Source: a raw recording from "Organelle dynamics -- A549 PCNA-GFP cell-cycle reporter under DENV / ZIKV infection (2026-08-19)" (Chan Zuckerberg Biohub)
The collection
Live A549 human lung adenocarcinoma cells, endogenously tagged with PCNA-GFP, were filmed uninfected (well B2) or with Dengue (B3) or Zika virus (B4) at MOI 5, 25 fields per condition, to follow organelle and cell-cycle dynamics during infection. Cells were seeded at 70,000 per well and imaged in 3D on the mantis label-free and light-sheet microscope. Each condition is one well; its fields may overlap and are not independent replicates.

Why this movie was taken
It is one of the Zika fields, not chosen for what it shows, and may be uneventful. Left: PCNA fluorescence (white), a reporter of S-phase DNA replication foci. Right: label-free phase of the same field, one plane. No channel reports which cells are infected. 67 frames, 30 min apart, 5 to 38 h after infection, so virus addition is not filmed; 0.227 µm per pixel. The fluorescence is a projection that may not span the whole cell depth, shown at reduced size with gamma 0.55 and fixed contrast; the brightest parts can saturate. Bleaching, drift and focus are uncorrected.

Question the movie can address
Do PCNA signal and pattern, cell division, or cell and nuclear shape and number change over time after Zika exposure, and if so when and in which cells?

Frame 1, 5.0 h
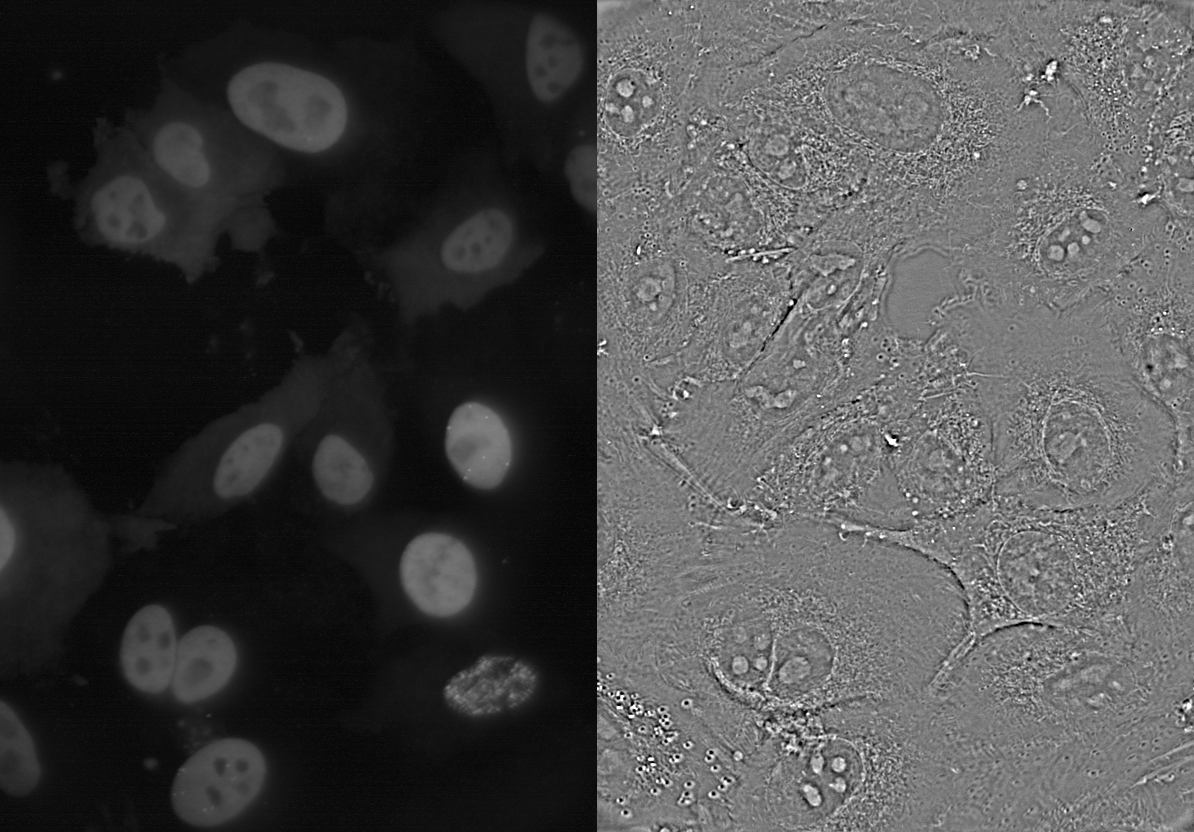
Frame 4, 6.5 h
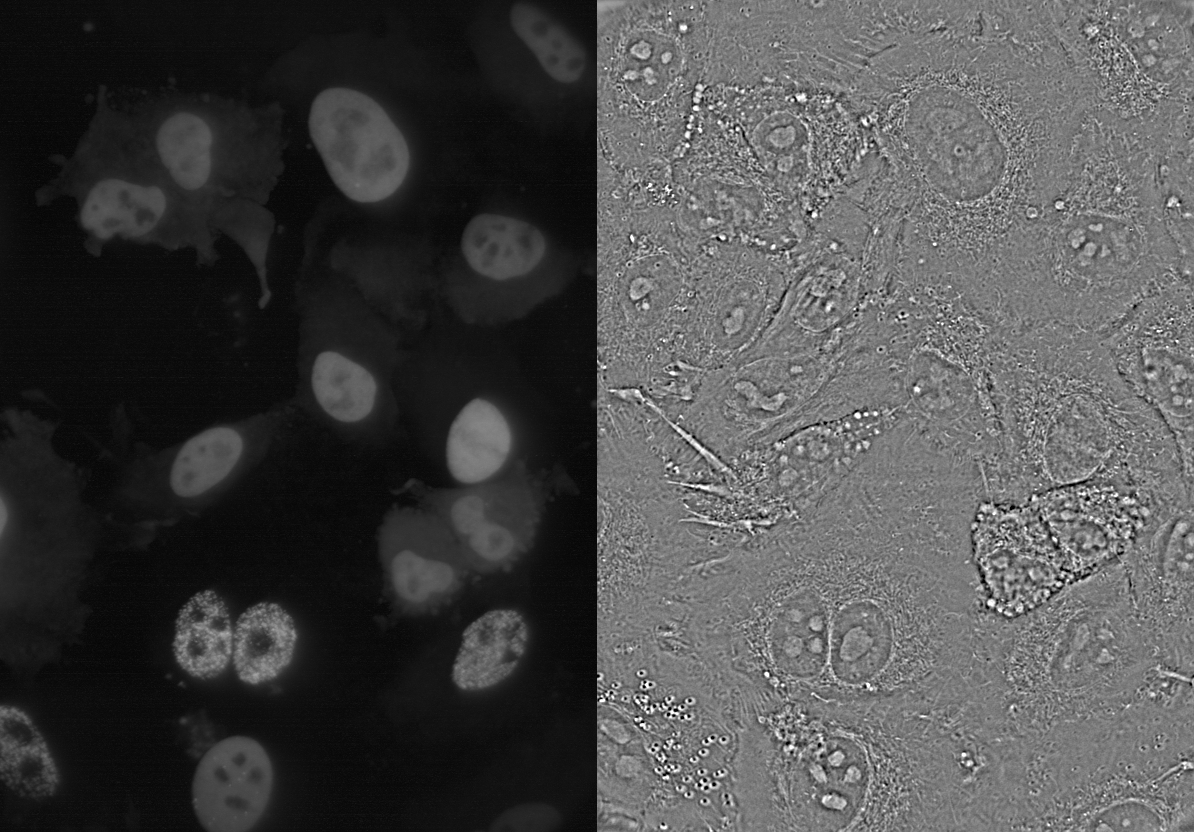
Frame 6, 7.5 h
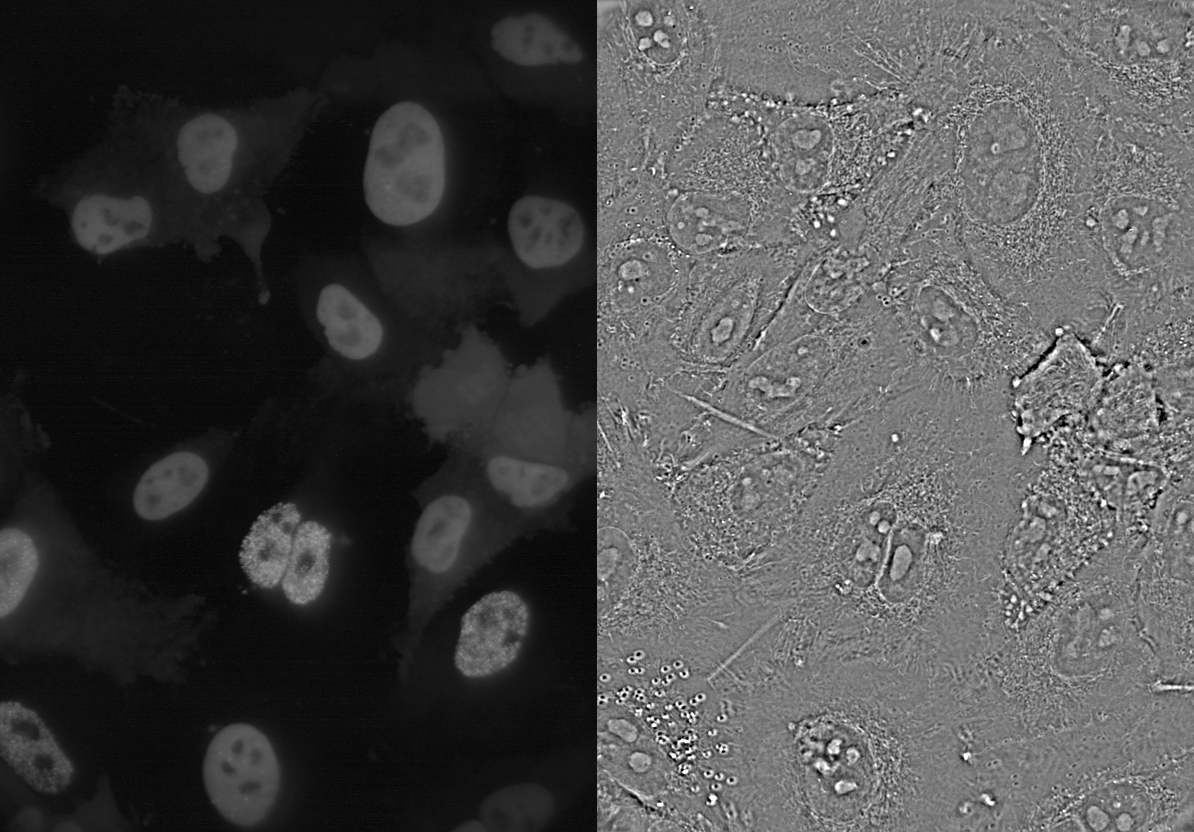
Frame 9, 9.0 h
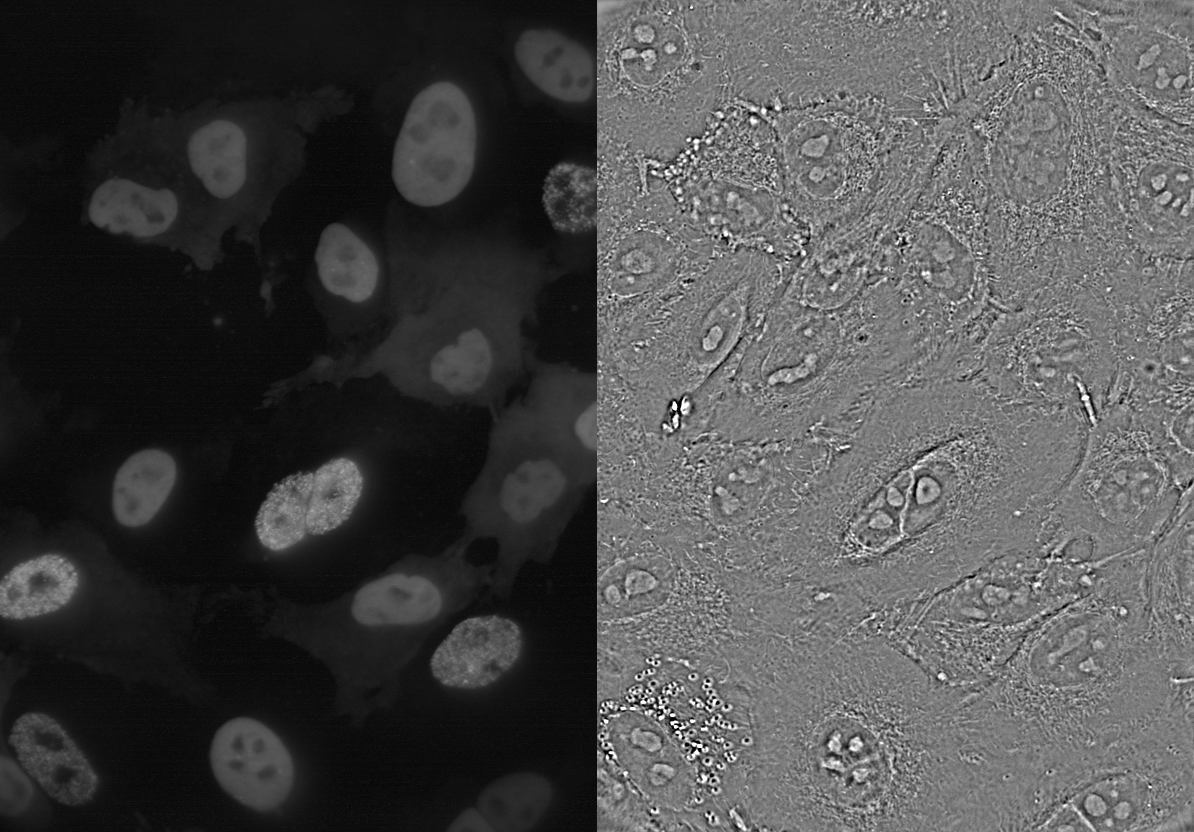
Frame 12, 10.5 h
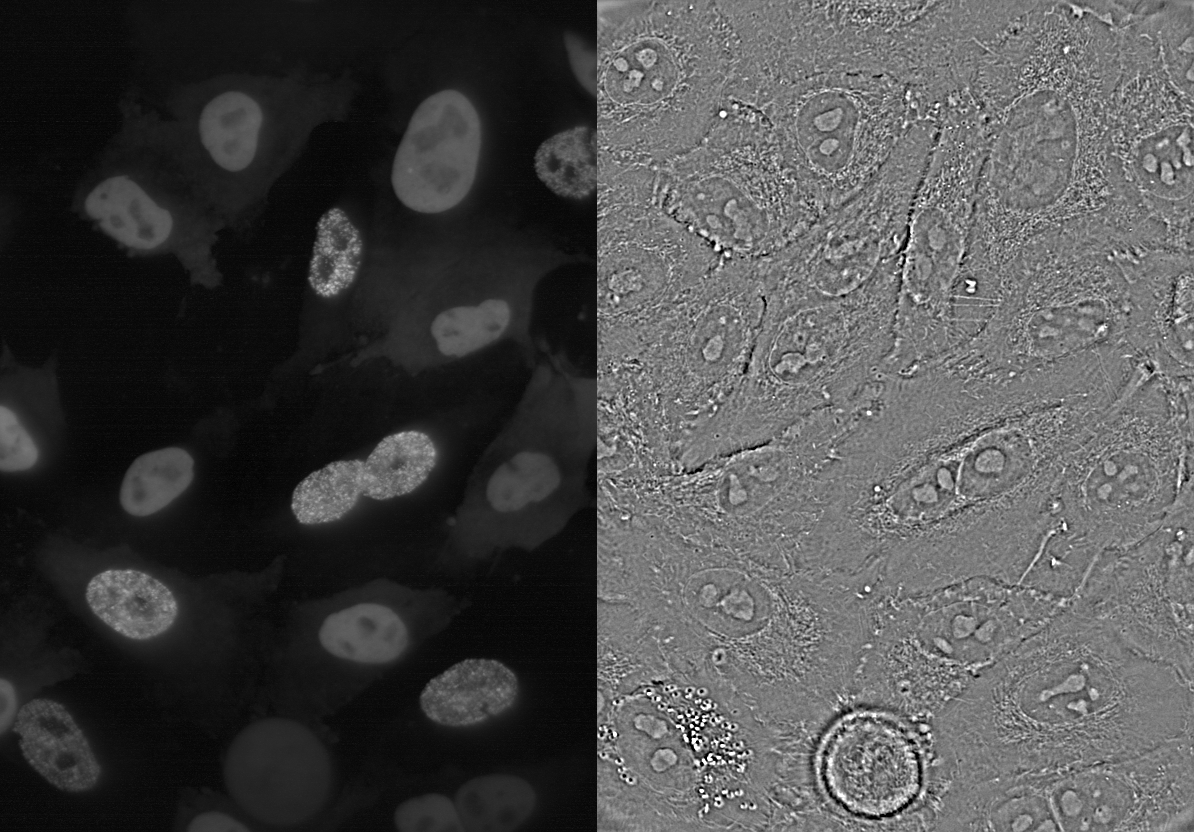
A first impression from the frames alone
New S-phase entries stop about ten hours before deaths cluster, while cells already replicating finish. Frames: PCNA foci appear in many nuclei between 6.5 and 18 h, and no later nucleus is seen going from smooth to foci. Nuclei already in S coarsen their foci and clear them, and mitoses continue to 28 h. The last focus-filled nucleus enters view at the left edge already replicating at 28.5 h. Loss of entry with preserved progression points to a G1/S block, not fork stalling. Inference: infection, crowding, light stress or the small number of eligible cells could each produce it. The uninfected fields described in the notes keep replicating, which favours a condition effect, but each condition is one well.

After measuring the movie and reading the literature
Fewer cells start DNA replication after Zika
In one Zika-exposed field none of the visible cells began copying its DNA after 18 hours (0 events, against 9 before) while several cells already copying finished, but two other Zika fields kept starting at lower rates and one of two uninfected fields slowed too, so a virus-caused stop is not shown.

PCNA gathers at replication sites, so a smooth nucleus that fills with fine foci has entered S phase. I asked whether entries stop in this Zika field and whether that is general.

The tests that would show a virus-caused G1/S block cannot be run: no channel marks infected cells, there is no EdU or p21 signal, and each condition is one well. The test that could be run, in other fields, went against a complete stop.

In this field the reader was right. Nine nuclei enter between 6 and 18 h and none later. Late computer flags are two dying cells and a tracking jump. Several nuclei in S at 18 h coarsen and clear their foci, and cells round up until about 28 h. Foci remain sharp late, so focus or display is unlikely to explain it, although the projection could hide single cells and the field edge hides neighbours. Exposure was 0 entries in 130-165 smooth-nucleus hours, after 9 in about 112.

Elsewhere, Zika 0116 has seven entries after 18 h, the last at about 31-32.5 h, and Zika 0068 has three, to 21 h. Both are below their early rates, though for 0068 not significantly once post-S nuclei are removed (p=0.067). Uninfected 0122 does not slow (6 late entries). Uninfected 0059 does, to 2 in 115.5 h, and the main field cannot be told from it alone. Pooled, late entry is 2.5 to 3.7 times lower in Zika than in control (10 against 8 events; p=0.054 or 0.008, depending on whether post-S nuclei are removed). Related cells make these values optimistic. I did not inspect possible missed entries in the two other Zika fields; finding some would shrink the gap.

Single-cell waiting times are also weak evidence. Two daughters born at 20 h stay smooth for about 17.5 h, but four uninfected daughters entered about 7, 11, 12 and 16.5 h after birth. A pair of nuclei at upper left was smooth from 5 h onward, so it cannot report a change at 18 h.

The best reading is a graded fall in entry in three Zika fields, appearing as a full stop here partly because few cycling G1 cells remain. That Zika causes it, and by what mechanism, is untested.

The record reports no result. The nearest paper I opened finds no G1/S or G2/M damage-checkpoint activation in Zika-infected neural progenitors. G1 arrest by other RNA viruses is known, in A549 for respiratory syncytial virus (abstract). I found no live S-entry count for Zika in A549 in a short search.

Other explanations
1. Complete Zika-induced G1/S block from about 18 h (about 8%). For: 0 entries in 130-165 nucleus-hours. Against: 10 later entries in 2 of 2 other Zika fields, several followed as ordinary S phases; it survives only if those cells are uninfected, which cannot be tested.
2. Too few eligible cells, field sampling (about 27%). For: two late smooth nuclei were already smooth from 5 h; others had finished S or were dying; cells move in and out. Two daughters born at 20 h stay smooth about 17.5 h, but uninfected daughters in 0122 entered only about 7, 11, 12 and 16.5 h after birth, so 17.5 h is barely outside the control range. Against: zero in that many nucleus-hours is lower than pooled control.
3. Crowding, medium exhaustion or light stress common to wells (about 10%). For: uninfected 0059 slows. Against: 0122 does not, and the main field becomes emptier.
4. Focus, bleaching, projection or display (under 5%). Foci stay sharp in the same movie at frames 49-61. A projection missing part of the depth could hide single early-S nuclei, and cropping by the field edge hides entries outside it, but S phase lasts many frames.
5. Fork stalling instead of an entry defect (under 5% here). Several nuclei finish S. Not excluded for cells in 0116 and 0068 that remain or die in S.

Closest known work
PMC9093132 (opened at passages) is the nearest paper opened: Zika in human neural progenitors, MOI 2. Same: the cell cycle is disturbed and cells still enter mitosis. Differs: it reports that neither the G1/S nor G2/M damage checkpoint is activated and that mitotic entry is unscheduled; another cell type, blots and fixed cells. In the passages read there is no live S-entry timing. Left as new: only the timed, per-nucleus count of S entries in Zika-exposed A549, in three fields of one well.
PMC3360651 (abstract only): respiratory syncytial virus matrix protein causes G1 arrest in A549 through p53; other virus, flow cytometry.
PMC5593535 (abstract only): classical swine fever virus, same family, p53 signalling and cell-cycle arrest.
PMC6104138 (abstract only): coxsackievirus A6 and G0/G1 arrest.
PMC13288479 (abstract only): Zika and West Nile in A549 activate the PERK stress response; a route to reduced G1 exit only by inference.

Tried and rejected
The first segmentation broke up replicating nuclei and was replaced. Raw automatic events were not used: late flags in the main field, 0116, 0068 and Dengue included dying nuclei and neighbour swaps. Missed starts were looked for separately, adding one in the main field (frame 7) and one in uninfected 0059 (frame 40-41). Their gallery was not inspected for the other two Zika fields or Dengue, so Zika entries may be undercounted, which would narrow the difference from control. Raw S fraction (main 0.30, 0.55, 0.31, 0.12, 0.22 by period; uninfected 0059 falls from 0.63 to 0.30, 0122 stays near 0.5) was not used as proof, since dead and G2 cells dilute it. Removing G2 nuclei depends on unbroken tracks, so some remain.

